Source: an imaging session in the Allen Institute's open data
# A motor cortex neuron that would have earned more water at rest

For twenty minutes, one neuron in a mouse's motor cortex controlled a water spout. Whenever the cell was active during a trial, the spout moved closer. The cell looked like a good choice, because while the mouse rested it fired burst after burst, enough to win most trials. Then the task began and it went largely quiet. The mouse earned water on 22 of 83 trials and never improved.

The failure is informative. The spout often stalled partway, which separates events that a successful trial packs into one second. Neighbouring cells turn out to switch on in two waves as the spout approaches, whether or not water follows. And the controlling neuron is quieter after rewards, so that success on one trial predicts failure on the next two.

## The circuit and the task

The cells lie 125 µm deep in primary motor cortex, at the top of layer 2/3. Excitatory neurons in this layer combine sensory and thalamic input, excite one another, and project to the layer 5 cells that carry motor commands. In this year-old male mouse, excitatory neurons made the calcium indicator GCaMP6s, which brightens when a cell fires. Twenty-three hand-picked cells were imaged about 19 times a second, through two rest periods totalling six minutes and then through the task. Responses below are given as percentage rises in fluorescence over a cell's baseline.

One of the 23, the conditioned neuron, drove the spout. After a tone, the mouse had ten seconds to bring the spout 6 mm closer, which took nine steps. The spout stepped faster the further the neuron's brightness rose above a fixed threshold, following the signal within about one image frame. The experimenter had set that threshold a little below the cell's median resting brightness. A lick at the final position released water. The spout stayed where it had stopped until the next trial, which could not begin until the neuron was quiet.

Mice usually learn this task within minutes. Across 78 sessions, Daie and colleagues (2026, bioRxiv preprint) found that hit rates rose by about 23 percentage points in 40 trials, as the conditioned neuron increased its activity more than its neighbours did.

This session had one unusual feature. After every trial the detector was blanked for about 2.3 seconds, in a slot reserved for optical stimulation. The records do not say whether light reached the brain or which cells it could have affected. Similar blanks occurred about every ten seconds in the second rest period.

## 1. The neuron goes quiet when the task begins

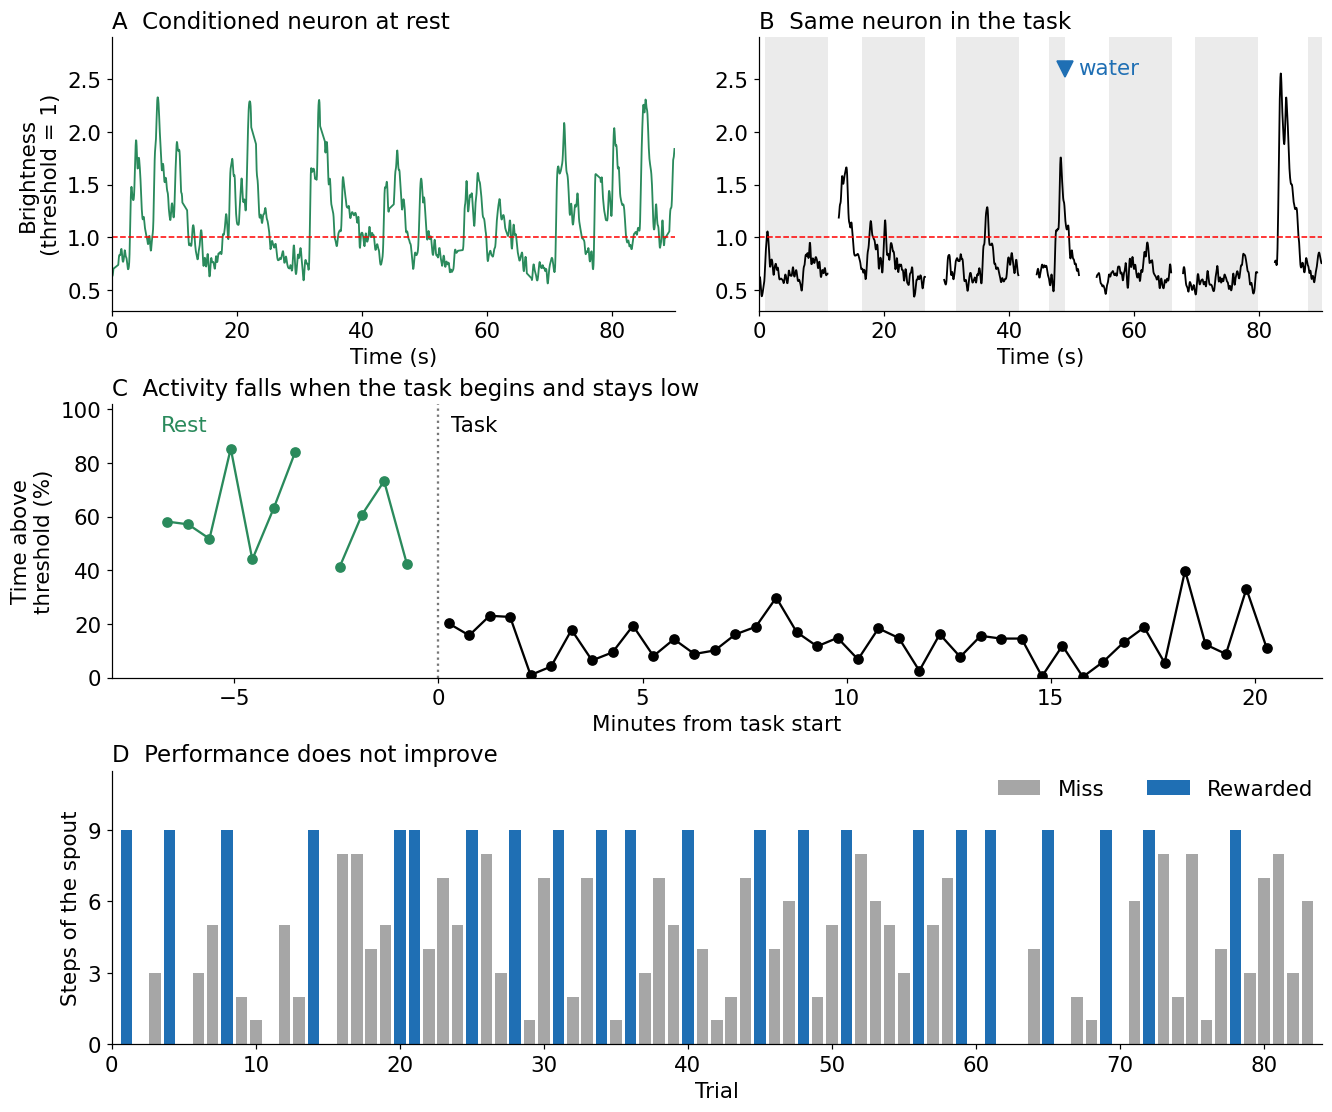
The conditioned neuron was above threshold (the red line in A and B) for 63% of the first rest period and 54% of the second. During the task that fell to 14%. Its bursts dropped from 9.3 to 3.9 per minute and became somewhat smaller. The change was already present in the first half-minute, and it persisted (C). In B, grey bands are trials and gaps are the blanks.

Resting activity would have been enough. A simple rule linking brightness to steps reproduces the outcome of 94% of the real trials. Applied to resting activity, starting from quiet moments as real trials do, it wins 100% of imaginary trials in the first rest period and 69% in the second. The mouse won 27%. It earned 8, 8 and 6 rewards in successive thirds of the session, and the distance the spout travelled showed no trend (D). It still wanted water: whenever the spout arrived, it licked within 0.6 seconds.

Dimming of the image does not explain the drop. The whole field did fade by about a tenth between the two rest periods. But from the second rest period to the task, the conditioned neuron's mean brightness fell by 34%, while the median neighbour's did not change. Two other cells that were busy at rest fell by 11%, and three rose by 16–23%. The conditioned neuron's lowest brightness did fall by about a fifth. Even if all of that were optical, correcting for it would bring its time above threshold only to 31%. The blanks alone are not enough either, since the cell stayed active through the rest period that contained them.

The probable cause is a change of brain state. Intracellular recordings in mouse motor cortex show that movement damps the slow voltage swings of quiet wakefulness, which lowers firing in some layer 5 neurons while others gain excitation (Schiemann and colleagues, 2015, Cell Reports). A cell that relies on such swings to fire would look ideal at rest and fade when the animal engages. That explanation is a guess for this neuron, because no record of posture or arousal was available. It also has a limit: in the same study, a small sample of layer 2/3 cells did not change their mean rate.

## 2. The neuron can still fire at its resting level, at the wrong time

The conditioned neuron had not lost the ability to sustain activity. On 13 occasions it held up the next trial, stretching the usual 2.2-second wait after the blank to between 3 and 14 seconds. In the three longest waits it was above threshold 79%, 64% and 80% of the time, as much as at rest. All 13 followed misses.

Just over half of its time above threshold during the task fell outside the periods when it could move the spout. The rules exaggerate this figure, since trials start when the cell is quiet and successful trials end in mid-burst. Even so, much of its output earned nothing and some of it delayed the next chance of water.

The tone did not recruit it. Its fluorescence changed by about 1% in the second after the tone. Only two of the 23 cells responded reliably at that moment, which is also when the spout withdraws. Nor did any recorded neighbour clearly foretell its bursts.

One reading is that the mouse occasionally relaxed after a failure, releasing the cell from suppression. If so, reward depended on activity favoured by disengagement, which would be a hard thing to learn. A rebound from the possible light stimulus is an alternative, although at rest the cell was no more active after blanks than before them.

## 3. Neighbours switch on in two waves as the spout approaches

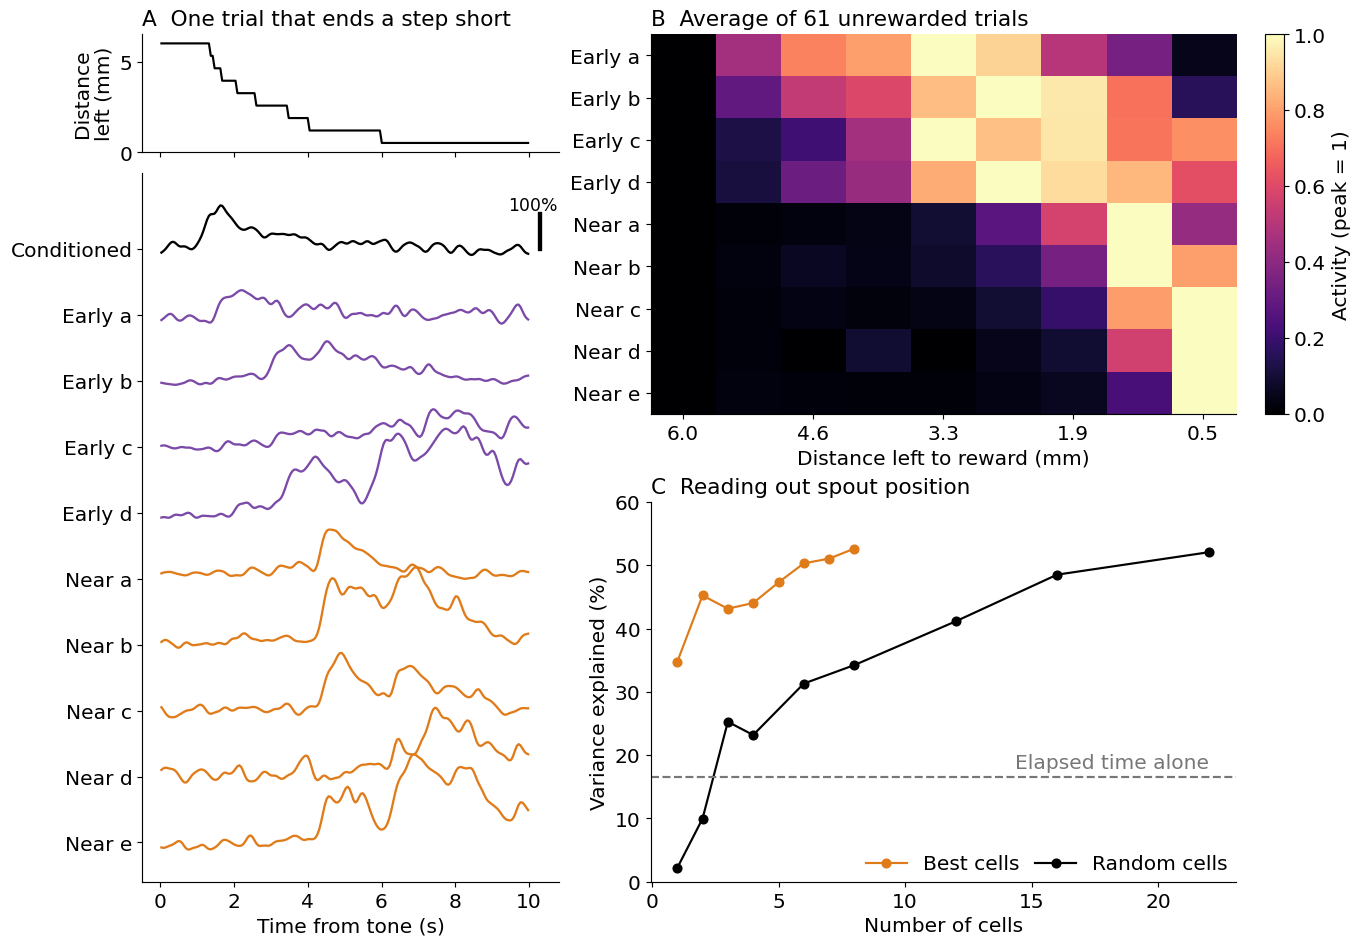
On the 61 unrewarded trials the spout stopped anywhere from zero to eight steps along its track. Sixteen of the 22 neighbours varied with its position more than expected from trials shuffled at the same elapsed time. In nine, position accounted for 14–55% of their variation and the tuning remained clear when the glow shared across the field was subtracted.

The nine fall into two groups (A and B). Four early cells reached half their peak activity with about 5 to 4 mm still to go, and were most active around the middle of the track. Five near cells stayed almost silent through the first half, then reached half their peak with about 2 to 1 mm to go. Their tuning is steep. The first three usually switched on together at the seventh step. In the last, the eighth step, just 0.7 mm more, raised mean fluorescence from 40% to 146% above baseline, although only five trials sampled that position. The two groups kept their places in both halves of the session, while the order within a group was less consistent.

These cells are not simply excited by the conditioned neuron. Its bursts during trials were followed by a 26% rise in the nine cells. Its 30 isolated bursts at rest were followed by a rise of 1%. Seven bursts between trials, with the spout still, gave an uncertain 16%.

For all five near cells and two early cells, position predicted activity on held-out trials beyond what elapsed time, brain motion and the conditioned neuron's recent firing could predict. For the two earliest cells it added nothing, so they may respond to the spout starting to move. Sideways brain motion, sampled every two seconds, was typically half a micrometre, far smaller than a cell.

The likely route runs through the body. In the published version of this task, a pole on the spout lets the whiskers sense its approach. The early cells may reflect that touch or the orienting it provokes. The near cells may accompany the jaw and tongue movements that begin once the spout seems within reach. Cells tuned to distance and cells tuned to actions taken at that distance would look alike here.

## 4. Two cells are enough for most of the readable position signal

A weighted sum of all 22 neighbours accounted for 52% of the variance in spout position on held-out trials (panel C above). Elapsed time alone accounted for 17%, and shuffled trials never exceeded 7%.

The best single cell gave about a third. An early cell paired with a near cell gave 45%, and six well-chosen cells gave 50%. Randomly chosen cells did much worse: twelve of them gave 41%. The plain average of all the neighbours gave only 23%, so it matters which cells are active.

A pair works because the two groups divide the track between them. One cell reports that the spout has left its start, and the other that it has almost arrived. Further cells mostly repeat one of those messages, so that without the best pair the other twenty still gave about 38%. The conditioned neuron itself, which sets the spout's speed, gave no usable readout of its position.

Information about progress was therefore present in the local circuit throughout a session with no learning. Having that feedback nearby was not sufficient to strengthen the cell that produced the progress.

## 5. Near misses separate approach from reward

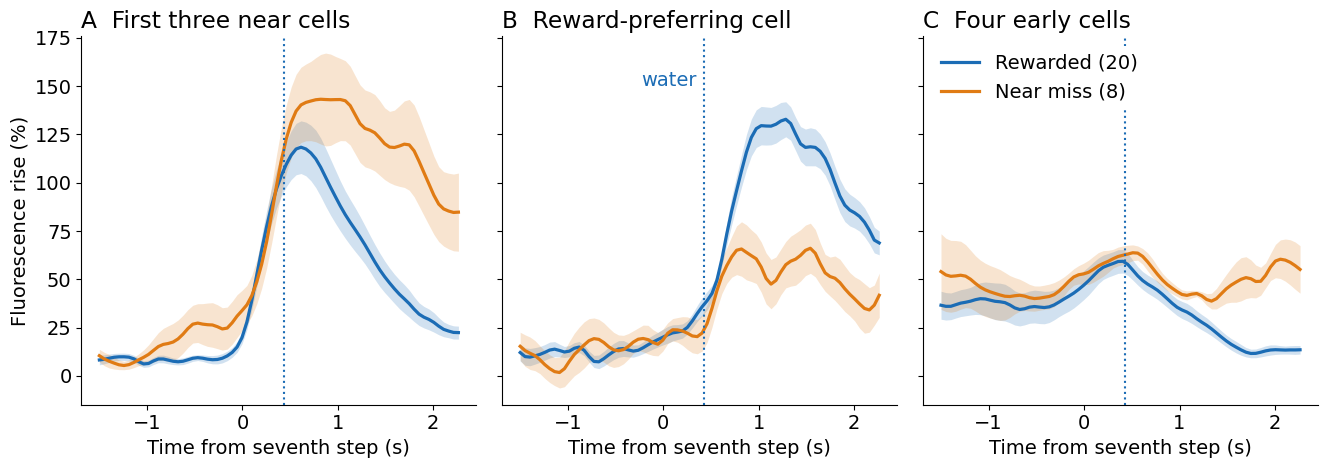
Rewarded trials had a typical sequence. The conditioned neuron reached half its peak about 0.7 seconds before water. Four near cells followed in the last 0.3 seconds. One further cell rose 0.3 seconds after water. On these trials alone, all five followers could pass for reward cells.

Near misses, in which the spout stopped one or two steps short, show otherwise. Eight lasted long enough to compare with 20 rewarded trials in which water came within a second of the seventh step. The figure shows means and their standard errors.

The first three near cells began equally strongly in both cases (A). After water, their signal fell away even though the mouse was licking about seven times a second. Without water they stayed on, at two to three times the rewarded level one to two seconds later. In six of these eight near misses the tongue never touched the spout. These cells therefore need neither water nor tongue contact, and steady drinking does not sustain them.

The late cell behaved in the opposite way (B). It responded to all 22 rewards, averaging 126% above baseline, with some decline over the session. In the matched comparison it reached 107% with water and 51% without. It prefers reward but is not exclusive to it. Its timing cannot distinguish the water from the valve click or the start of rhythmic licking.

The early cells also stayed on when water failed to come (C), averaging 49% above baseline against 19% with water. One further near cell barely responded on rewarded trials but fired strongly in two of the eight near misses, too few to call it a failure cell.

Outcome signals are known in mouse motor cortex (Levy and colleagues, 2020, Neuron). Here a simple motor account would suffice. Both groups could belong to the attempt to reach the spout, which ends when drinking begins. The rewarded spout has also moved past the positions that most of them prefer. Nothing in this session requires an abstract error signal.

## 6. After a reward, the next two trials usually fail

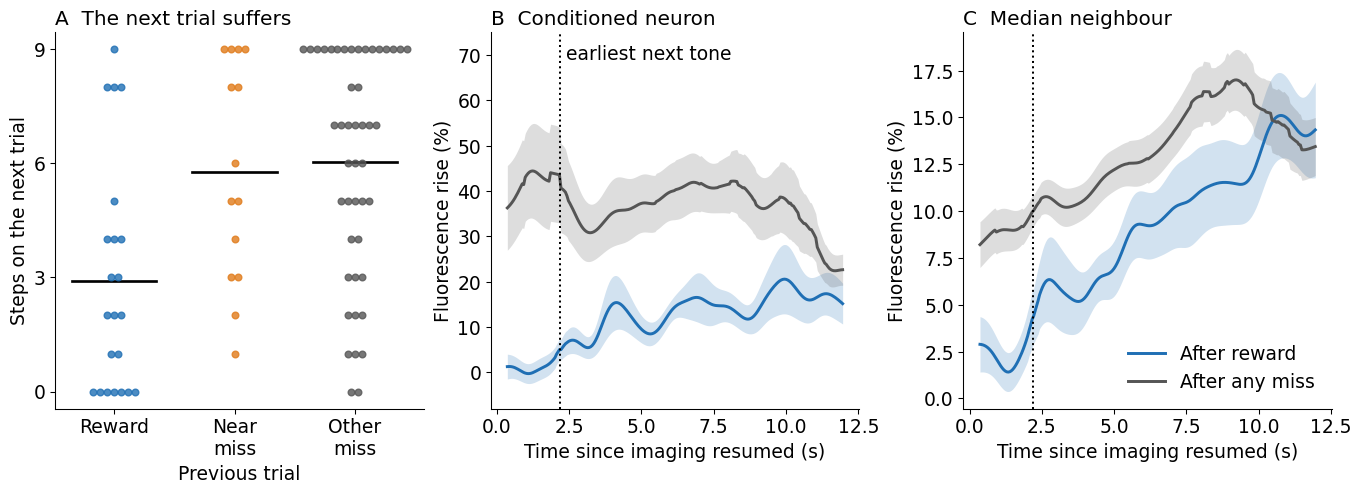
Only 1 of the 22 trials following a reward succeeded, compared with 20 of the 60 following a miss. The spout advanced an average of 2.9 steps after a reward and 6.0 after a miss (A), a gap that shuffled trial orders produced about once in ten thousand tries. The effect was the same size in both halves of the session.

Recovery was gradual. On the second trial after a reward, which began about 22 seconds after the water, the spout advanced 5.0 steps, but only 2 of 21 such trials succeeded. Later trials averaged 6.5 steps, and 18 of 39 succeeded.

The conditioned neuron stayed low through most of the first trial after a reward (B), although that trial began about seven seconds after the water and after licks on the spout had ended. It produced a burst in 27% of trials after a reward and 57% of trials after a miss.

Its neighbours were lower too (C), but this need not be an effect of water. In the pause before the next tone, the median neighbour sat 2–3% above baseline after a reward and 8–9% after a miss. Yet it was nearly as low, at 4%, after misses in which the spout had barely moved. The higher level followed misses that left the spout standing partway along its track, where it excites the early cells. Blood flow or a focus shift of about a micrometre could add to the dimming, though neither would remove the conditioned neuron's whole bursts.

Exhaustion from the winning burst is probably not the main cause. At rest the cell burst every six seconds or so, and its 13 unrewarded bouts between trials were followed by a normal 5.9 steps. Near misses were followed by 5.8, although their bursts were about a third smaller than winning ones. The conditioned neuron was also quiet just after near misses, so the immediate lull is not unique to water, but those trials did not spoil the next attempt.

The likeliest explanation is that drinking and its aftermath put the circuit in a state that disfavours this cell and fades over roughly half a minute. Any strengthening produced by a reward was outweighed on the very next attempt. Whether this prevented learning is a guess that one session cannot test.

## 7. Different groups of cells are active at rest and in the task

No single shared signal dominated the population. The strongest common fluctuation accounted for 22–24% of the variance, both at rest and in the task. What changed was which cells acted together. The pattern of pairwise correlations was similar between the two rest periods (0.70) and between the halves of the task (0.86), but less so between rest and task (about 0.5).

The first three near cells were almost silent at rest and shared little but background glow. In the task they were a tight group, with correlations of 0.73–0.77, because the arriving spout recruited them together. With the spout far away, their correlations were only about 0.2–0.3. Their response sizes also rose and fell together from one reward to the next. Their frame-to-frame noise was independent, which argues against one cell having been outlined three times.

A different trio was tightly linked at rest (0.62–0.75) and loosened in the task (0.42–0.50). At rest it alternated with the conditioned neuron, with correlations of −0.29 and −0.38 in the two periods. Its bouts coincided with small shifts of the brain in depth, so they may mark moments when the mouse moved, and a change of focus may contribute. The opposition vanished in the task. The trio was no brighter on average during the task, so it is unlikely to be what held the conditioned neuron down. These changes most likely reflect different shared inputs in the two states, and they do not imply rewiring.

Two cells went their own way. Both were quiet for most of the task, apart from occasional large events. Twelve minutes in, one produced repeated waves for about 35 seconds, peaking more than 1,100% above baseline. Just over a minute after that began, the other had an episode of similar length, peaking near 850%. The median neighbour stayed near its usual level through both. Prolonged bursting in single neurons is a plausible cause, but the trigger is unknown.

## What this session adds

In this one mouse, high activity at rest was a poor guide to what a neuron would supply during a task. The cells around it followed the spout's approach and distinguished arrival from reward, while the cell that mattered was quiet in the task and quieter still after success. Every trial ended with the stimulation slot, so a contribution from light cannot be excluded. Because the cells were chosen by hand, their proportions should not be taken as a census of motor cortex. The session suggests a testable idea: how readily a neuron can be conditioned may depend on whether the states of trying and of being rewarded allow it to fire.

